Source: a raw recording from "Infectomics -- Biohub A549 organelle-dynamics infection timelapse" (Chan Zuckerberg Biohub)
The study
Live A549 human lung adenocarcinoma cells carrying fluorescent reporters are imaged in 3D over time on Mantis, a combined label-free and light-sheet microscope, in three conditions: uninfected, Dengue virus (MOI 5) and Zika virus (MOI 5), with 81 fields each.

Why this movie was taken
It is one field of the uninfected control well, B2 (no virus or vehicle added), for comparison with the infected wells. It was not chosen for what it shows and may be uneventful. Left panel: fluorescence, green = CAAX-mScarlet (plasma membrane), magenta = H2B-IFP (nucleus). Right panel: label-free phase of the same field, one plane. No channel reports infection. There are 11 frames, 120 min apart, from 5 h to 25 h after the other wells were infected (taking the archive's 'hours post perturbation' as the first frame). Scale 0.260 µm per pixel. Fluorescence is a projection that may not span the cells' whole depth, reduced in size, with gamma 0.7 and fixed contrast; the brightest parts can saturate. Bleaching, drift and focus are not corrected. Fields of one well can overlap, so they are not independent replicates.

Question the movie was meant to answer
What do the shape, position and number of uninfected cells and their nuclei do over these 20 h, if anything changes, as a baseline for the infected wells?

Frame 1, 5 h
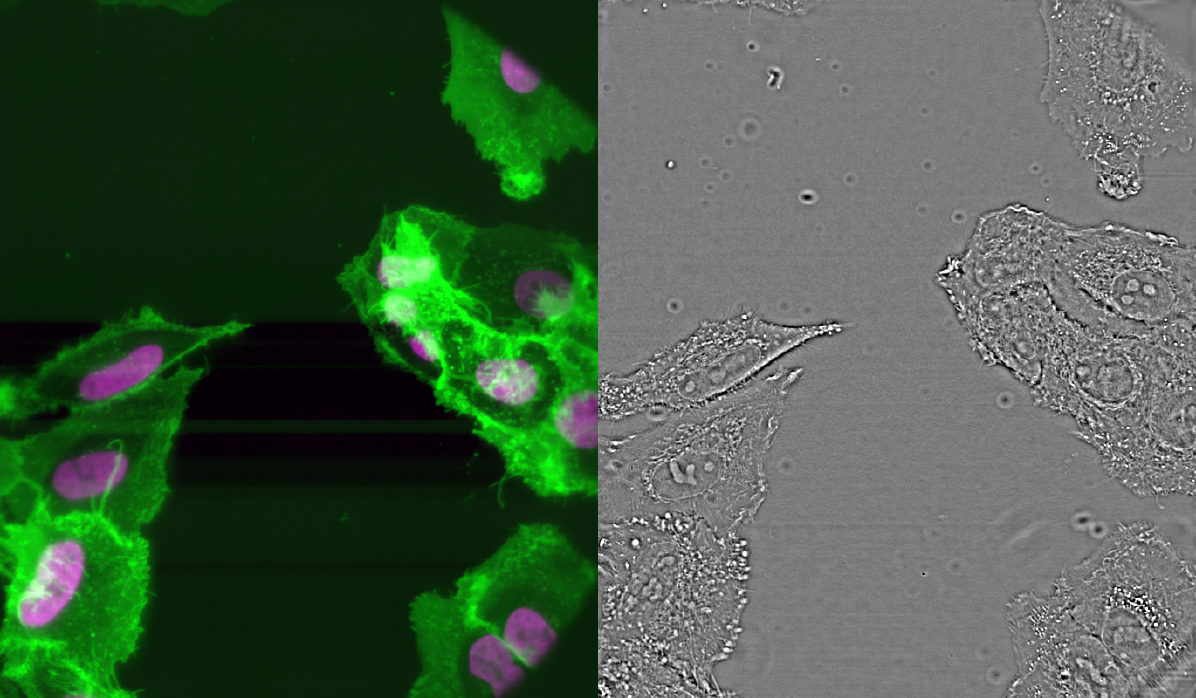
These are A549 cells, a lung adenocarcinoma line that spreads flat, crawls, adheres to neighbours in loose epithelial islands and divides roughly once a day in other cultures. CAAX-mScarlet is tethered by a lipid tail to the inner face of the plasma membrane, so it outlines edges, ruffles and contacts. H2B-IFP sits in nucleosomes and reports chromatin. With no virus added, this well tests how much movement, division, death and reshaping the cells show on their own, the background against which any Dengue or Zika effect must be judged.

At 5 h the cells are sparse and well spread, covering a little over a third of the substrate and leaving open ground between islands. The visible nuclei, about a dozen, are mostly smooth ovals with nucleoli in phase, so these cells look to be in interphase, with no clear mitotic figure or dying cell. Fine protrusions fringe the free edges, and one cell on the left extends a tapered process into the gap, which suggests motile margins, though one frame cannot show direction. In the central island, membrane signal overlies several nuclei, probably upper-surface folds or overlapping neighbours projected together. Two small H2B bodies at its free edge, about 60 µm² each, could be separate nuclei, or one nucleus so pinched that its neck is too thin or lies outside the imaged depth. Two nuclei lie close across a membrane seam in the lower island, possibly sisters from a recent division.

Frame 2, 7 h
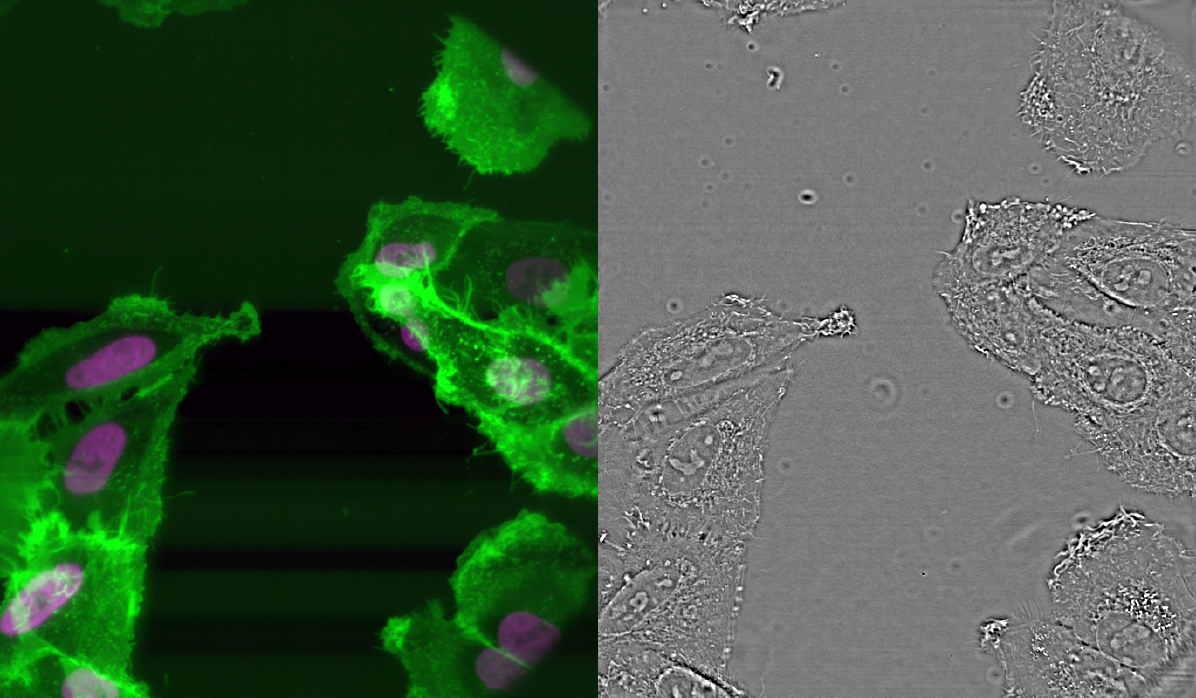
Over these two hours the cells remodel their margins and contacts while staying spread, with no visible mitotic rounding or death. This is probably actin-driven protrusion and adhesion turnover. The isolated upper cell loses its knobbed extension, and its margin becomes broad, rounded and spiked, with a fine trailing fibre, as expected if a weakly attached process was pulled in while neighbouring edge spread. In the lower island, one cell develops a ruffled, fan-shaped front, probably a lamellipodium, while the paired nuclei stay together.

The two upper left-hand cells close much of the notch between their free edges. Membrane strands span a remaining gap, consistent with contact zippering, though junction proteins are not labelled. The tapered process now ends in a ruffled knob but has scarcely advanced.

In the central island, the bright membrane sheet withdraws from the uppermost nucleus, which keeps the two-lobed H2B outline it had at 5 h, so the sheet is probably a fold or neighbour lying over it. The two small H2B bodies beside it are now joined by a thin chromatin neck. One strongly constricted nucleus therefore fits better than two nuclei or fragments, and the overlapping neighbour could be what pinches it.

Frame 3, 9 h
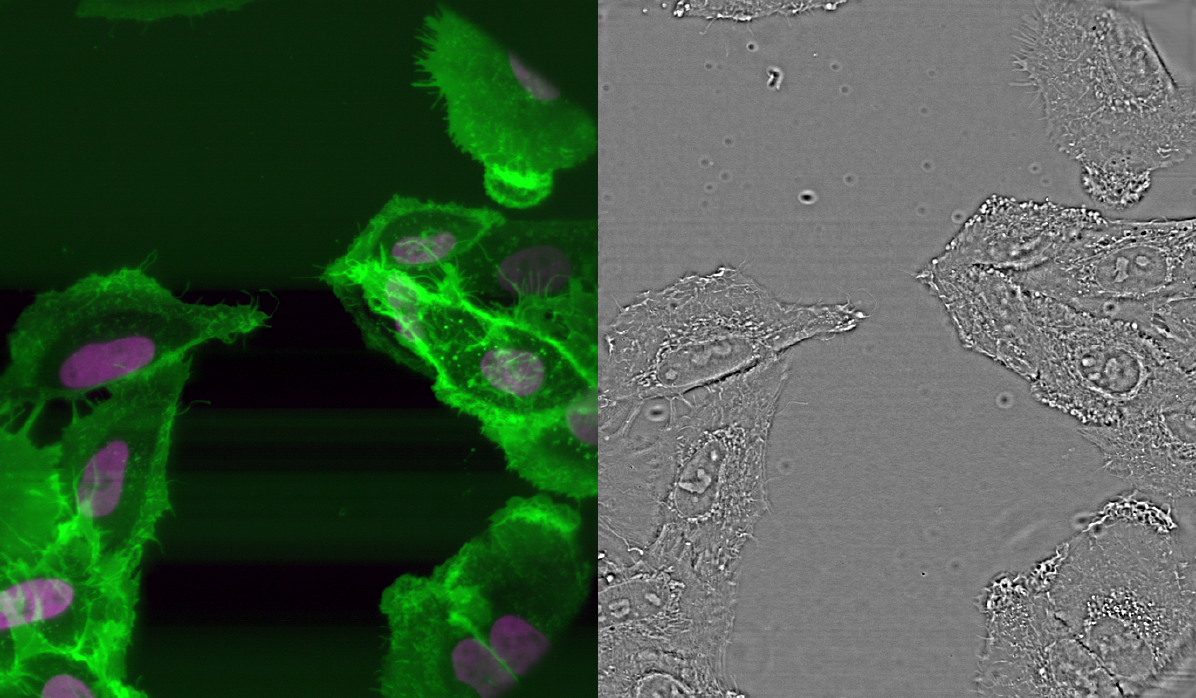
The cells keep migrating and reshaping without mitotic rounding or death. The isolated upper cell appears to repolarise: the bright patch on its left margin disappears, and a rounded, ruffled lobe grows toward the central island. Fine spikes on the opposite margin, resembling retraction fibres, suggest that its rear is withdrawing. Rac-driven actin assembly probably powers the new front, though neither is labelled.

Across the open gap, the left-hand cell spreads its upper edge, and its knobbed process becomes a taper with filopodium-like threads. The central island draws its facing edge into a point, so the gap narrows without contact. The lower island's ruffled front also advances, and its neighbour spreads outward beside the still-paired nuclei.

The membrane sheet in the central island thins into strands. The pinched nucleus beneath it widens at its neck and now reads as one waisted body with a small dark hole at the waist, while its projected area stays near 115 µm². This supports a single constricted nucleus over fragments, and fits pressure easing as the overlying membrane thins, although force is not measured. The strand-bridged gap on the left persists, weakening my zippering interpretation.

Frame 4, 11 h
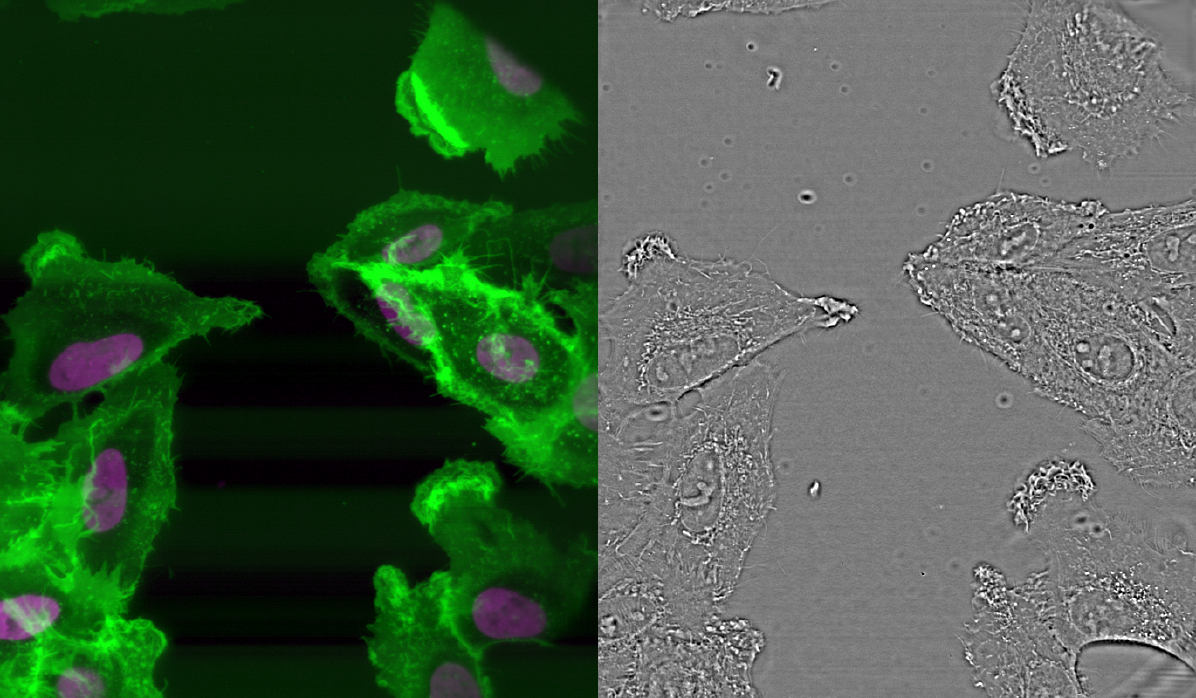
The cells keep crawling, but individual cells change direction within hours. The isolated upper cell gives up the lobe it had aimed at the central island and builds a ruffled crescent on its left margin, where spikes stood at 9 h. Spikes now fringe its lower right, so my repolarisation at 9 h was short-lived. Competing actin-rich fronts probably drive these turns.

In the lower island, the paired nuclei move apart as both cells carry ruffled fronts outward. A smooth, concave edge now borders cell-free substrate behind them, consistent with a tensed rear pulling away, though a membrane seam still joins the pair. If sisters, they are dispersing.

The upper left-hand cell adds a ruffled lobe while its process stalls. Membrane fills much of the strand-bridged gap below, partly reviving contact closure. In the central island, the constricted nucleus fills out to about 150 µm². Its two lobes now meet along a broad waist with a cleft and a dark hole, while a neighbour's membrane edge still crosses it, so one deformed nucleus is recovering its shape. No mitosis or death is visible.

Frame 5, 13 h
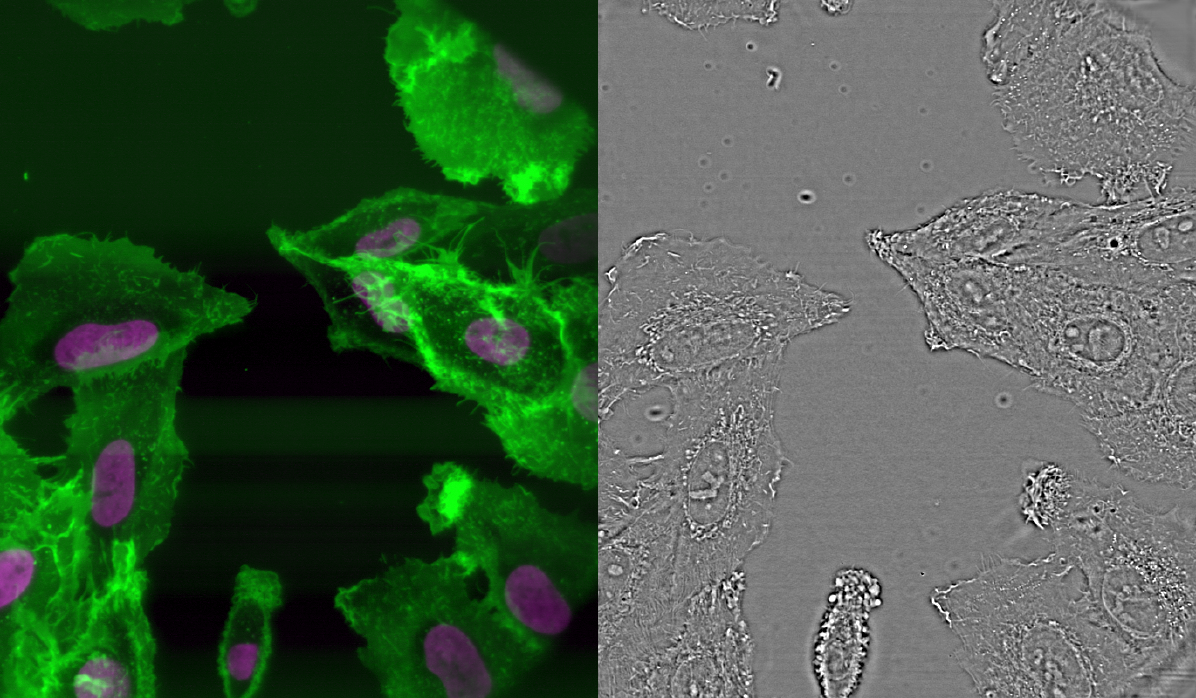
The cells keep migrating, and the most obvious newcomer arrives from outside the field: a narrow cell with a small nucleus and a ruffled or blebbed tip now enters the cell-free gap from below. Its poor spreading could mean fast crawling, recent division or stress, but its nucleus is not visibly fragmented, and its birth was not seen. It raises the local cell count without a division recorded here.

The isolated upper cell turns again, flattening its left crescent and pushing a ruffled lobe to the edge of the central island, though one projection cannot establish adhesion. A ruffled membrane border also crosses its upper flank, probably the front of another cell arriving from above, although no second nucleus is in view and a fold of its own surface is possible. The central island's tip advances, and its free edge bows inward between the tip and a new lower corner, as expected if actomyosin tension pulls between anchored points.

In the lower island, one cell flattens its ruffled lobe into a broad sheet while its neighbour's front shrinks to a knob; the pair stays joined, and the concave rear gap is no longer visible. The left-hand gap widens again, so closure at 11 h was not stable. No mitosis or death is evident.

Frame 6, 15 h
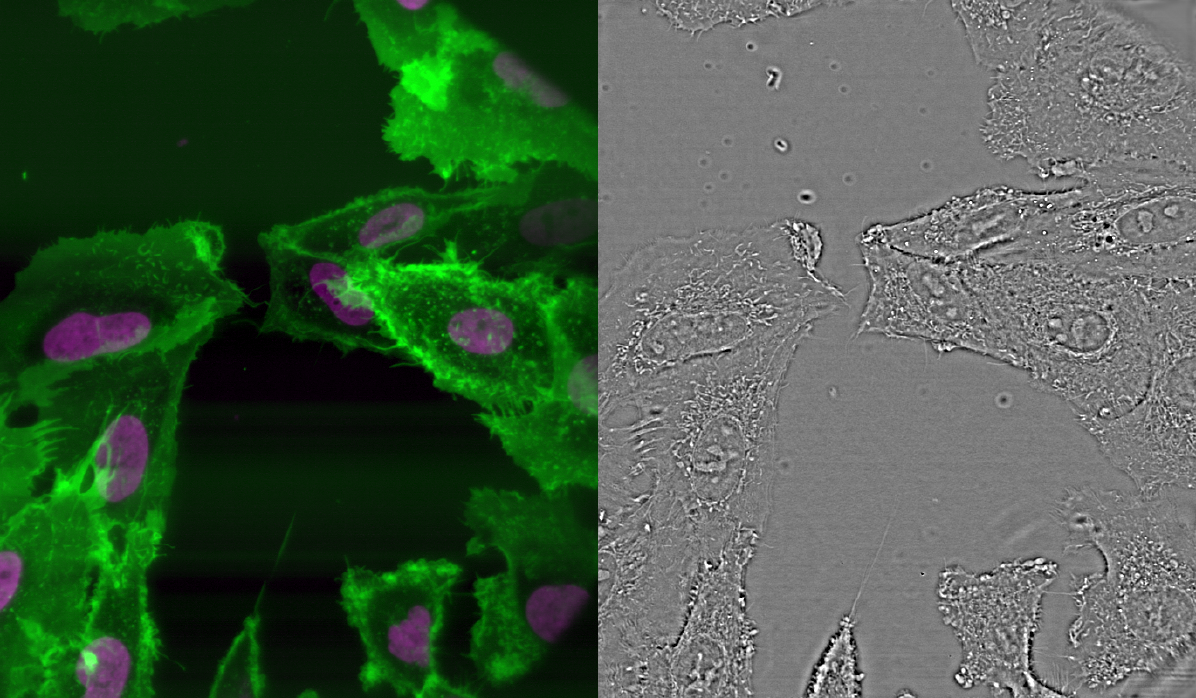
The cells keep crawling, and local pairings both form and break. The paired cells in the lower island come apart, exposing substrate where their seam was. The left one contracts into a narrower, ruffled body with a newly notched nucleus, which probably reflects cell-shape or cytoskeletal strain, though chromatin damage cannot be excluded. Its neighbour also loses its ruffled knob.

The newcomer's body withdraws by about 13 µm and leaves a straight thread nearly 30 µm long. The thread reaches about 15 µm beyond the front seen at 13 h, so the cell probably advanced farther between frames and then pulled back from a still-anchored retraction fibre; a thin new protrusion is the alternative. The cell above brings its nucleus to the field edge and overlaps the isolated upper cell, whose lower margin now also meets the central island, so it is no longer alone.

Across the gap, the left-hand cell's threads reach almost to the central island, whose point broadens into a concave edge held between two corners. The once-constricted nucleus shifts toward this edge and reads as one elongated, waisted body of about 170 µm², largely clear of the neighbour's membrane. The left-hand gap nearly closes again. No mitosis or death is evident.

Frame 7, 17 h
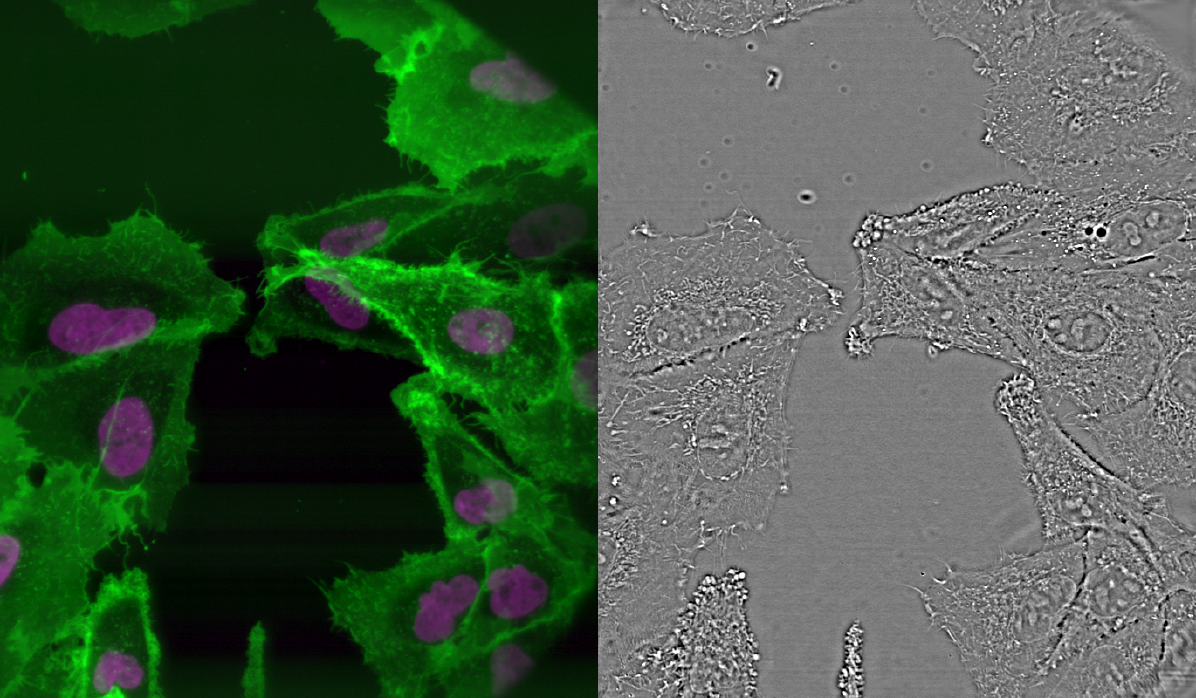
The cells keep exchanging neighbours, and the largest change is crowding in the lower island, where four nuclei now lie in place of two. One cell there extends a narrow body and ruffled tip up to the edge of the central island, probably crawling along or over it. Immigration from outside the field could explain the extra nuclei. A division between frames is also possible, since mitosis and respreading could just fit into two hours, but no mitotic figure was caught and identities cannot be followed.

On the left, the bottom cell narrows and pulls away from the cell above, leaving wavy, retraction-fibre-like strands as new substrate opens. The newcomer's long thread is gone, so that attachment probably released.

Across the central gap, the left-hand cell resorbs its ruffled lobe into a flat, spiked sheet, while the facing island corner rounds into a knob; contact is still not made. The bright-edged neighbour spreads back over the island's waisted nucleus, which keeps its size and is not pinched again, so overlap alone does not constrict it. No death is evident.

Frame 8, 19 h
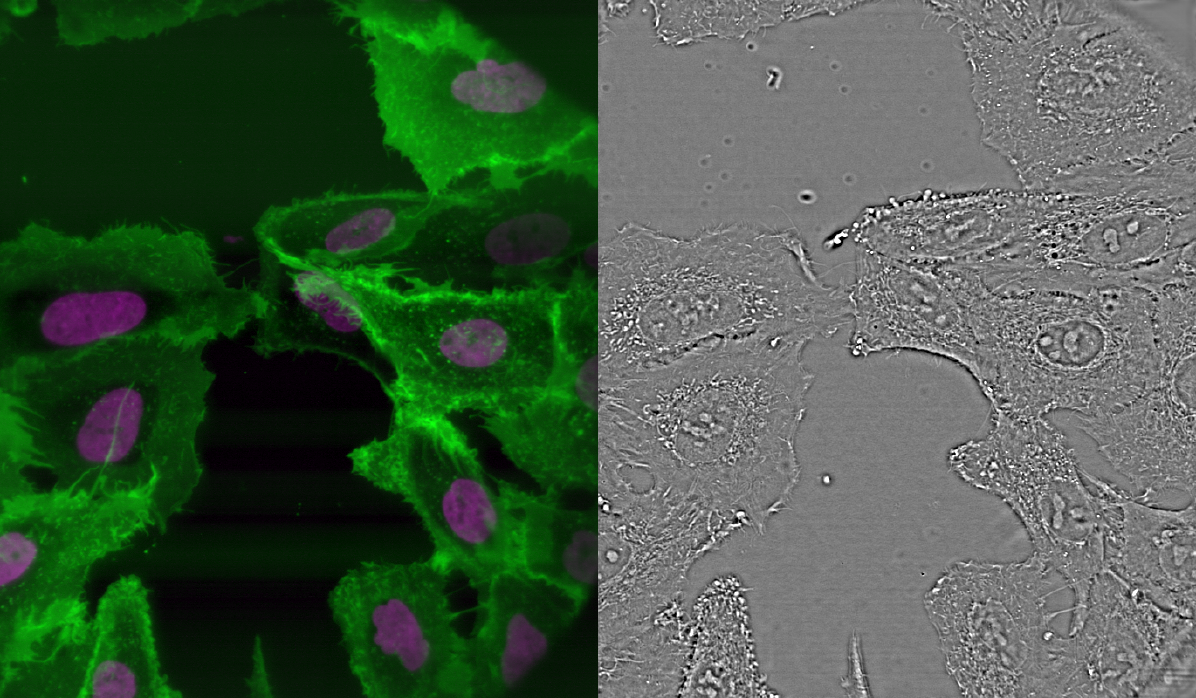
The cells keep closing gaps at some edges while opening them at others, and the left-hand cell now bridges the central gap it has faced since 5 h. Its tapered front reaches and touches or slightly overlaps the central island, although adhesion cannot be judged without a junction marker. The island cell has resorbed its knob, and its free edge is a smooth arc between this meeting point and the narrow cell below, as expected if contractile tension pulls between two anchors.

That narrow cell flattens its tip against the island's underside and pushes a second ruffled lobe into open substrate. Its nucleus, notched and half covered by a neighbour's membrane at 17 h, is now a smooth oval; its H2B was one continuous body at both times, so one nucleus has changed shape. Below it, the cell with the lobed nucleus pulls away from its neighbour, leaving thin tethers that resemble retraction fibres. The nucleus stays lobed, while the left-hand cell's waisted nucleus becomes smooth and has swollen from about 215 µm² at 5 h to 320 µm², as expected if it is growing through the cell cycle, although spreading flatter would do the same. Nuclear shape thus varies without virus. No mitosis or death is evident.

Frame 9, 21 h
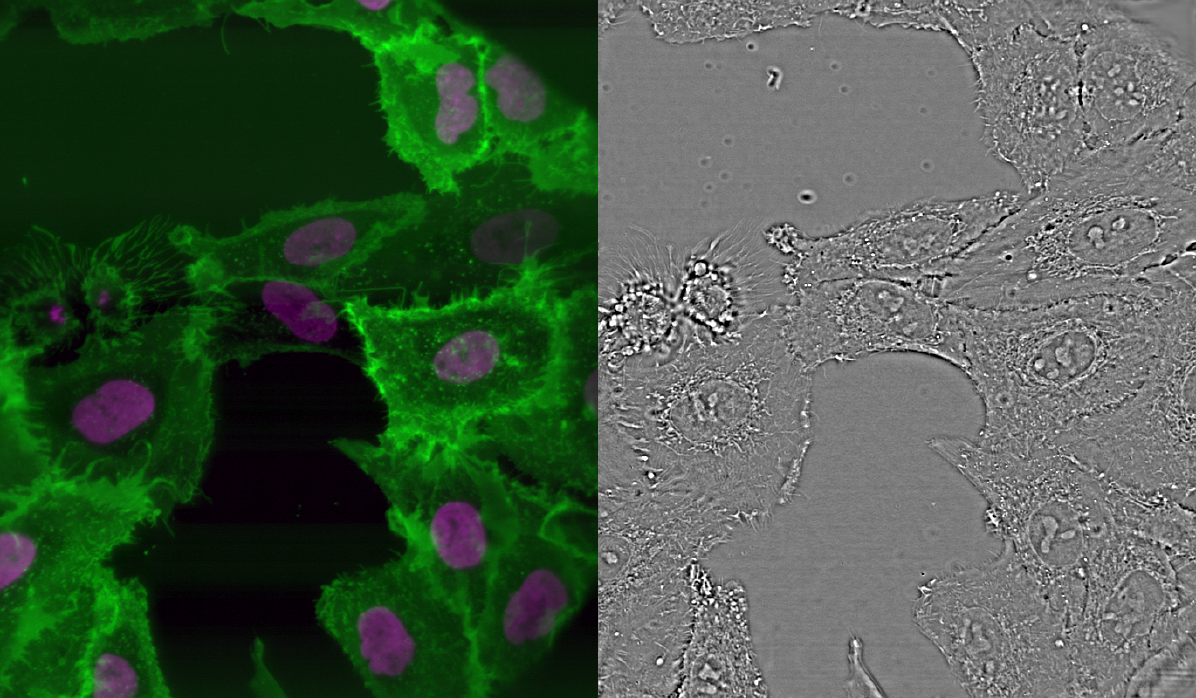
The left-hand cell appears to be dividing, the first division caught in this well. In place of its flat body and large oval nucleus sit two small, rounded, phase-bright cells joined at a narrow cleft, each with compact H2B signal, as expected in late mitosis or cytokinesis. Radiating retraction fibres mark its former spread area; in other cultured cells such fibres guide daughters back into the mother's footprint [PMC7614879]. Paired bodies argue against apoptosis, though the next frame must confirm survival; the chromatin may look small because the projection misses part of these tall cells.

Rounding ended this cell's bridge to the central island, but the neighbour below now reaches the island and keeps the gap closed. At the upper right, two nuclei flank a straight membrane seam centred near where one large, lobed nucleus lay at 19 h. A short phase-dark bar sits midway along the seam, as a midbody would, and both nuclei hold several small nucleoli. This is probably another division completed between frames, though an arrival remains possible.

The island's bright membrane edge withdraws, leaving its once-constricted nucleus as one oval of about 200 µm², so that nucleus was deformed, not fragmented. The lower island's tethered gap closes again.

